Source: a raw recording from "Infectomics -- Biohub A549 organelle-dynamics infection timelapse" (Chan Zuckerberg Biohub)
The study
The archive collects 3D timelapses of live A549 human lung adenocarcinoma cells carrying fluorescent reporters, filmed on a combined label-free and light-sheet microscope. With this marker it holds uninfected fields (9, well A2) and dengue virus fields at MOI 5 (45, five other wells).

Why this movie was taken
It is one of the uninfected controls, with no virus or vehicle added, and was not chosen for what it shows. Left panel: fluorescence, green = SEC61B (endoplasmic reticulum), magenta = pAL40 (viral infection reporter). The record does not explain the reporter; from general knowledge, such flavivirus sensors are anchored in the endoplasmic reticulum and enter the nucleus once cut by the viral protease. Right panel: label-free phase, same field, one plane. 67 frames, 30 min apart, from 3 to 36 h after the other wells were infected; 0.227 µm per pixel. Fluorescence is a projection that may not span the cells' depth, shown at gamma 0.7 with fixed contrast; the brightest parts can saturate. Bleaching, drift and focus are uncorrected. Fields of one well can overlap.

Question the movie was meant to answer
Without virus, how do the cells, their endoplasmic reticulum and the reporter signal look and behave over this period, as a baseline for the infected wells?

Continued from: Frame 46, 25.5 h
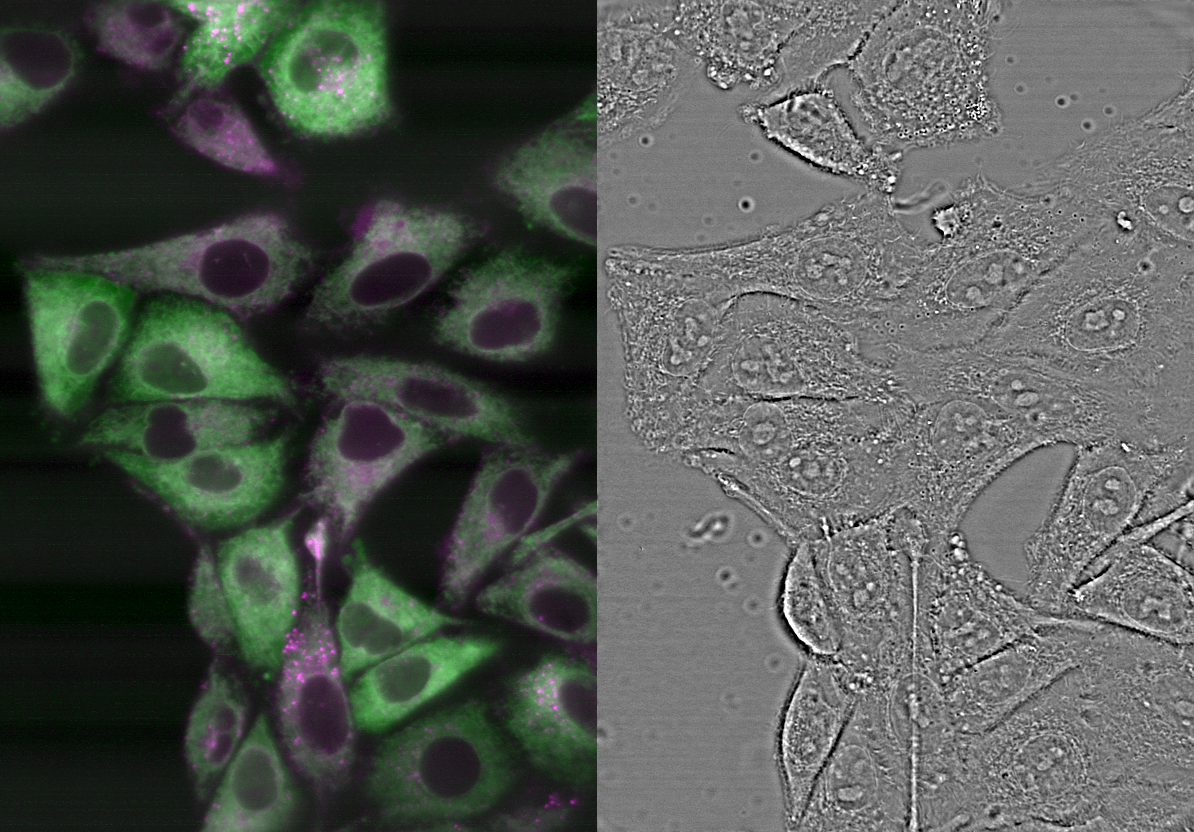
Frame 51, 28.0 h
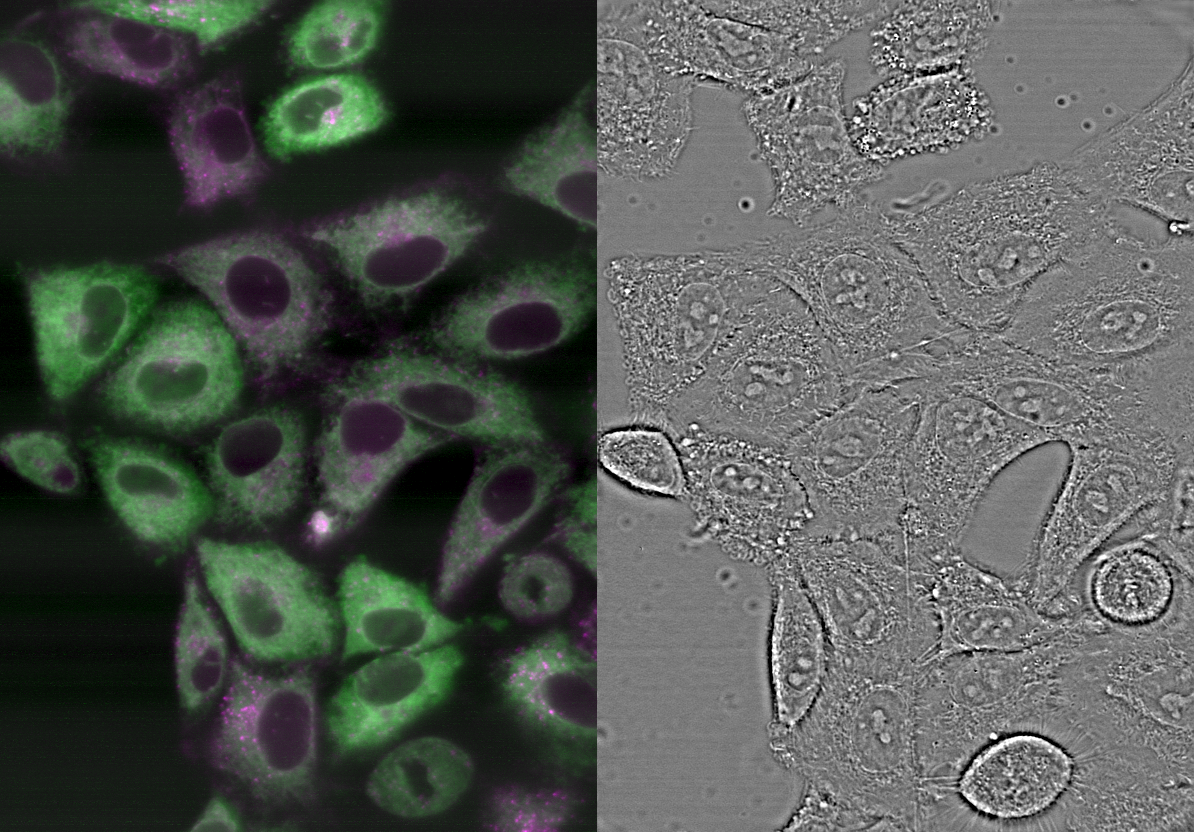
Three more uninfected cells enter mitosis. The bright-ER cell at the top rounds up by 26.5 h and is two daughters by 27.0 h, each with a rimmed nucleus and reporter clustered beside it by 28.0 h. The right-hand cell rounds by 27.5 h. The broad lower cell still has an outlined nucleus then, yet by 28.0 h is rounded on retraction fibres with SEC61B excluded from a central band, probably the metaphase plate.

The squeezed cell's bilobed nucleus becomes a smooth oval by 27.0 h as its neighbours part, strengthening the mechanical-load reading.

The knob at the tip of the taut strand rounds into a compact vesicle cluster by 26.0 to 26.5 h, positive for SEC61B and reporter. The strand beneath it thins to a faint thread by 28.0 h, so a migrating cell has probably left its tail tip behind. The reporter-rich cell's own process runs beside the cluster and is withdrawn by 27.5 h, so it is a less likely source. The cluster's brightness probably reflects packed membrane, not activation. A small spindle-shaped cell crawls up the island's margin, then rounds beyond it; phase shows no clear sign of death. No intact nucleus fills with reporter.

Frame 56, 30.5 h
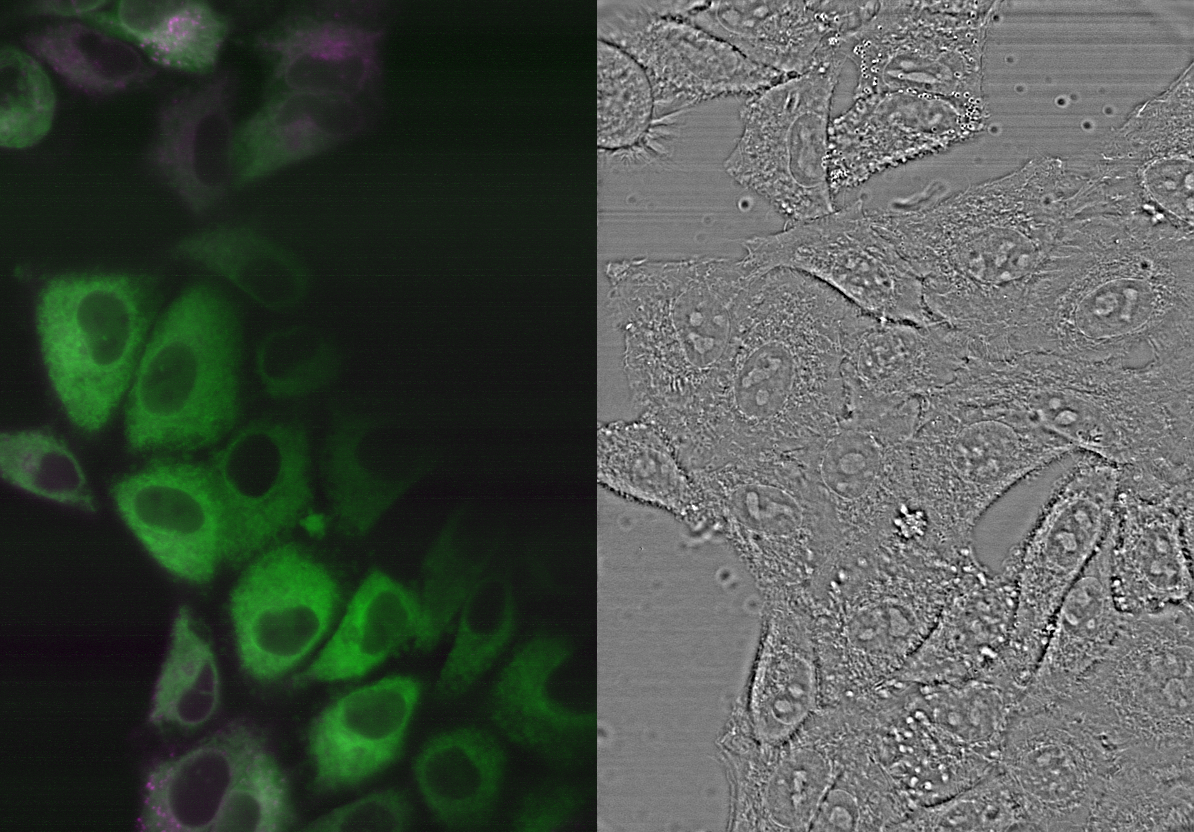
Uninfected cells keep dividing and respreading. The right-hand and broad lower cells, rounded at 28.0 h, have each become two daughters by 28.5 h; all four are flattening by 29.0 to 29.5 h, one alongside the elongated cell by the gap. A bright-ER cell at the top border rounds at 29.0 h and is respreading with blebs by 29.5 h, so it probably divides too.

The cell right of the tall bright-ER pair has only fine lines in its nucleus at 28.5 and 29.0 h. At 29.5 h, still flat, it shows a branched SEC61B intrusion and phase no longer shows its nucleoli, so this is probably prophase, when envelope infolding deepens in HeLa cells (PMC10338514). It is two compact daughters by 30.0 h, so spindle assembly through separation took under about 30 min. By 30.5 h the upper-left cell is rounded on retraction fibres, probably entering mitosis.

The small cell beyond the margin re-elongates and flattens, so its rounding was reversible. The vesicle cluster persists.

At 30.5 h SEC61B and reporter dim or vanish across much of the island, reporter even where SEC61B stays bright, while phase shows intact cells. This is most likely uneven illumination or focus, not ER loss. Reporter is therefore unreadable there; through 30.0 h no nucleus fills.

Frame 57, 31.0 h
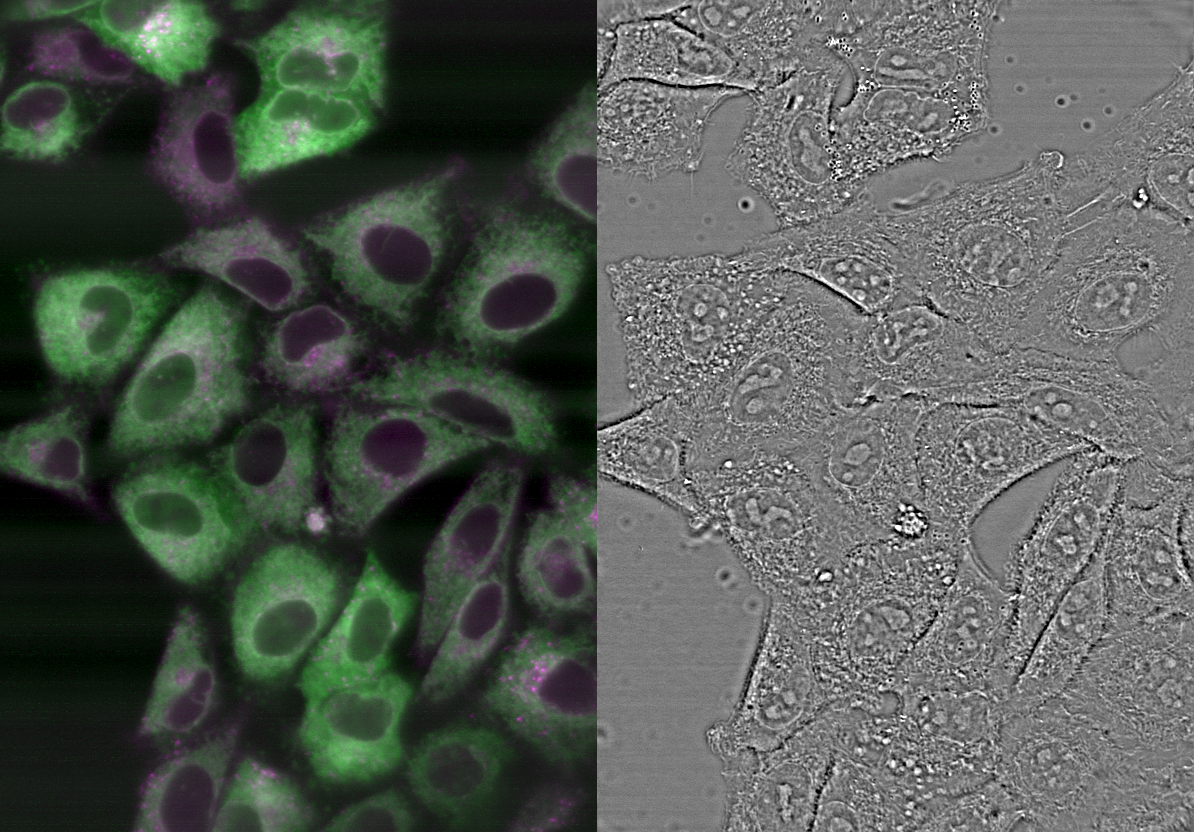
The uninfected cells' ER and reporter are intact: SEC61B again forms lacy networks and nuclear rims throughout the island, and reporter returns, including in the shed vesicle cluster. Such a broad recovery within 30 min supports the earlier reading of an optical dropout at 30.5 h, not ER loss and regrowth.

The rounded upper-left cell is replaced by a flattening cell with a rimmed nucleus and a reporter cluster beside it. It may be a daughter whose sister lies outside the field, but no pair is visible, so reversed rounding remains possible and my mitosis call is unproven.

Several nuclei are indented or lobed. The small cell below the upper edge has reporter clustered in its nuclear concavity, probably organelles around the centrosome. A fine SEC61B line enters an oval nucleus nearby, whose nucleoli are still plain in phase. It is probably an envelope infolding, but similar fine lines sat for hours in the nucleus of the cell that divided at 30.0 h, so a fine line alone does not signal mitosis.

Faint reporter haze is seen over many nuclei, but it stays below the cytoplasmic signal, so there is no sign of activation.

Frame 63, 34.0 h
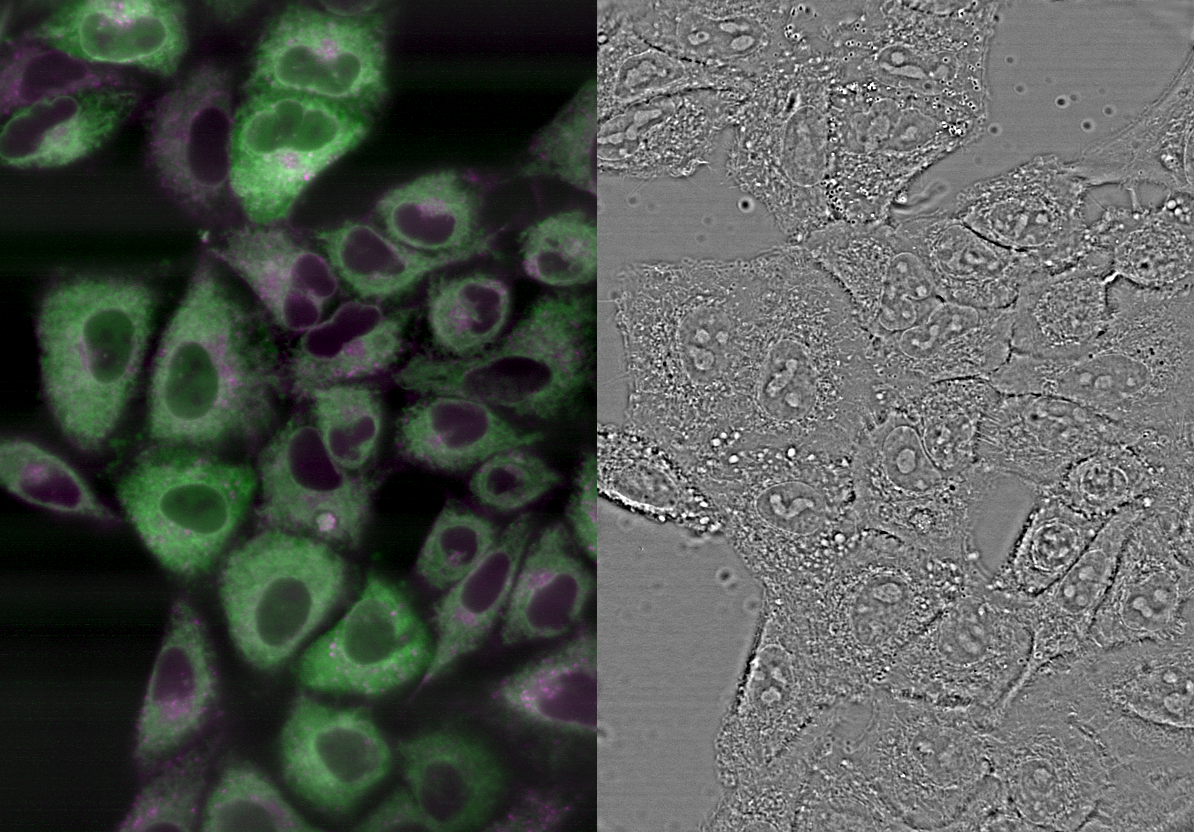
Four uninfected cells divide in quick succession, crowding the island's right half with small daughters. The cell above the gap is rounded around an ER-free chromosome zone at 31.5 h and is two daughters by 32.0 h. The broad cell near the upper edge loses the fine nuclear line of 31.0 h by 31.5 h. At 32.0 h, still flat, it shows a new branched SEC61B intrusion and its nucleoli are gone in phase, and at 32.5 h it is constricted in cytokinesis. This again links branched intrusions, unlike fine lines, to mitotic entry. The elongated cell beside the gap is cleaving at 33.0 h, and the cell at the right is in mitosis at 33.5 h and divided by 34.0 h.

SEC61B soon rims the daughter nuclei. Several are indented around reporter clusters, probably organelles near the centrosome, but none fills with reporter. Neighbouring nuclei deform too: two flatten against each other at 32.5 h and are lobed by 34.0 h, consistent with compression.

From 32.5 h the shed vesicle cluster lies within a neighbour's outline, with that cell's ER around it, so it may have been engulfed, though it could simply lie above or below that cell.

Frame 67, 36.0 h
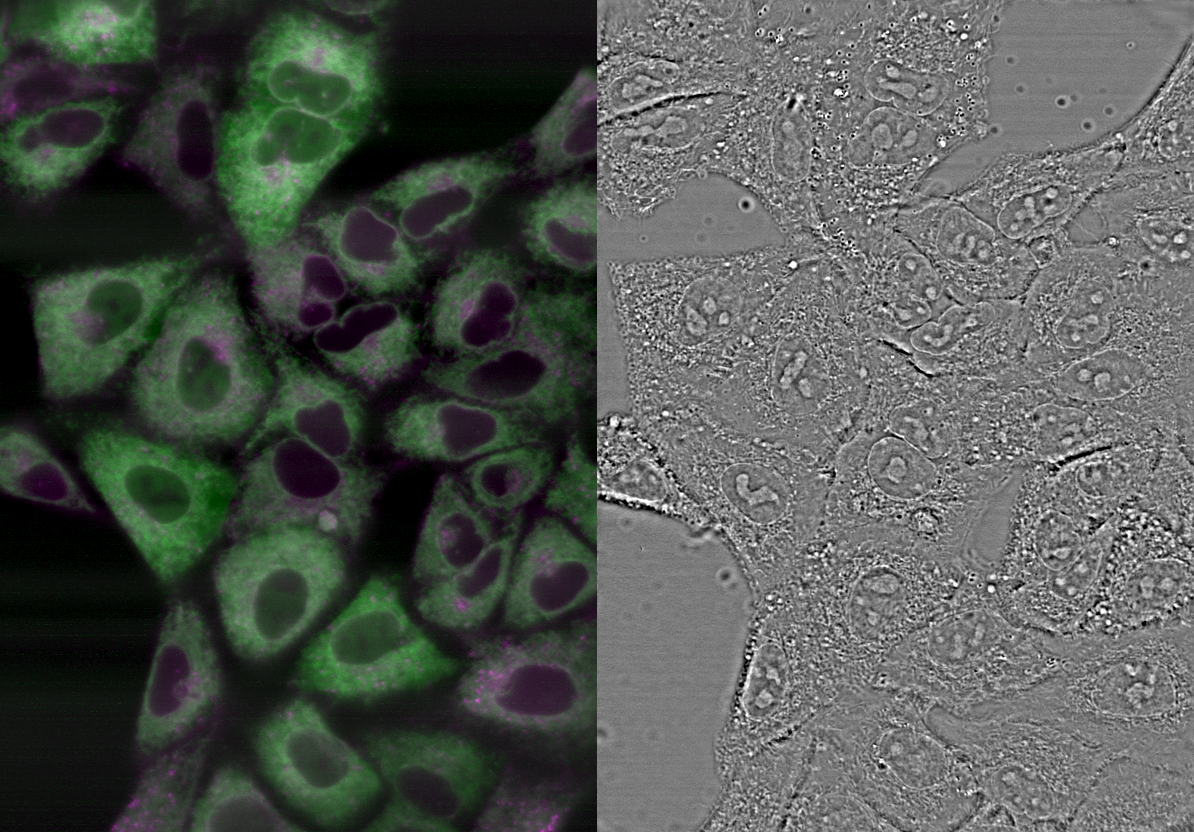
The uninfected cells end the movie spreading and tightening contacts, with no clear division in this interval. The rounded cell below the large gap re-elongates after 35.0 h, joining a smooth, concave free edge that probably reflects actomyosin tension, and the small gap inside the island narrows as its neighbours spread.

Nuclei remain deformable. In the cell beside the vesicle cluster, the nucleus curls around ER and reporter at 34.0 h, appears as several lobes at 34.5 h, then becomes one heart-shaped nucleus by 35.5 h as the cell extends upward. Changing load or pressure from centrosomal organelles could explain this, without mitosis.

The vesicle cluster stays within its neighbour's outline, making engulfment more plausible but still unproven.

Through 36.0 h, the baseline is frequent division, mobile cells and a continuous ER with dense juxtanuclear patches. Reporter clusters indent or overlap some nuclear edges, but no nucleus fills diffusely, so neither lobing nor juxtanuclear reporter alone should count as infection.

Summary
These uninfected A549 cells keep a continuous ER while they crawl, divide and respread. SEC61B marks lacy networks, nuclear rims and dense juxtanuclear patches, and the ER follows spreading arms, usually behind ER-poor ruffling tips. At 3.0 h the cells form separate islands. By 5.5 h they are linking into a chain, by about 25.5 h they make a nearly continuous sheet, and by 36.0 h crowding has left only a few gaps.

Division recurs from about 6 h, with clusters near 11, 18, 24, 28 and 32 to 34 h. Each dividing cell rounds up, often on retraction fibres. Its nuclear rim disappears, SEC61B is often excluded from the chromosome zone, and ER rims the daughter nuclei, typically within about an hour. Daughters then flatten, some after transient blebbing. Nuclei indent and smooth again as neighbours move. Most reporter follows the ER and nuclear rims, with a small share in puncta, often beside the nucleus, on organelles whose identity is unknown. The puncta become about half as dense over the movie. No death is clearly seen.

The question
The movie answers this clearly for this field, and partly for the baseline as a whole. Without virus, cells stay mobile and proliferative, the ER stays continuous, and no nucleus fills with reporter, including after mitosis (11.5, 18.5 and 25.5 h) and in crowded, lobed nuclei (36.0 h). Reporter over a nucleus is typically about half that in the cytoplasm around it, and never reached it (at most about 0.9). Faint nuclear haze, juxtanuclear puncta and wide variation in SEC61B level are normal here.

For comparison, in one infected field (well A3) by 12.5 h most measured nuclei hold more reporter than their cytoplasm, and the ER pattern of the reporter is largely lost, so the same reading does detect activation. A published sensor of this design behaves likewise (PMC9640912). Some cells in other fields carry no visible reporter, so they could be infected without showing it.

Reporter is unreadable over much of the island at 30.5 h, probably an optical dropout. Projection, saturation and uncorrected bleaching rule out firm claims about slow intensity trends or fine ER structure. One field cannot give the false-positive rate.

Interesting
1. Nuclear lobing is common and reversible (12.0 to 17.5 h, 25.5 to 27.0 h, 34.0 to 36.0 h). It probably reflects load from neighbours, changing tension or pressure from centrosomal organelles. I am confident of the reversibility, moderately of the cause. Confinement, myosin inhibition, and lamin and centrosome imaging would test it.

2. Branched SEC61B intrusions fill part of two nuclei just as their nucleoli vanish, within 30 min before division is evident (29.5 and 32.0 h). They are probably prophase envelope infoldings, and a similar network crosses a third nucleus at 7.0 h. Fine lines differ: they sat in one of these nuclei for some ten hours, and came and went in the other. Confidence is moderate. Minute-scale 3D imaging with lamin, tubulin and chromatin markers would test it.

3. The tip of a migrating cell's taut tail swells and, between about 26 and 28 h, is left behind as a vesicle cluster; from 32.5 h it lies within a neighbour's outline. It may carry ER protein between cells, which could put reporter signal in a cell that did not make it. Its origin is probable; uptake is plausible but unproven. Mixing differently labelled cells, with confocal sections, a lysosome marker and uptake inhibitors, would test it.

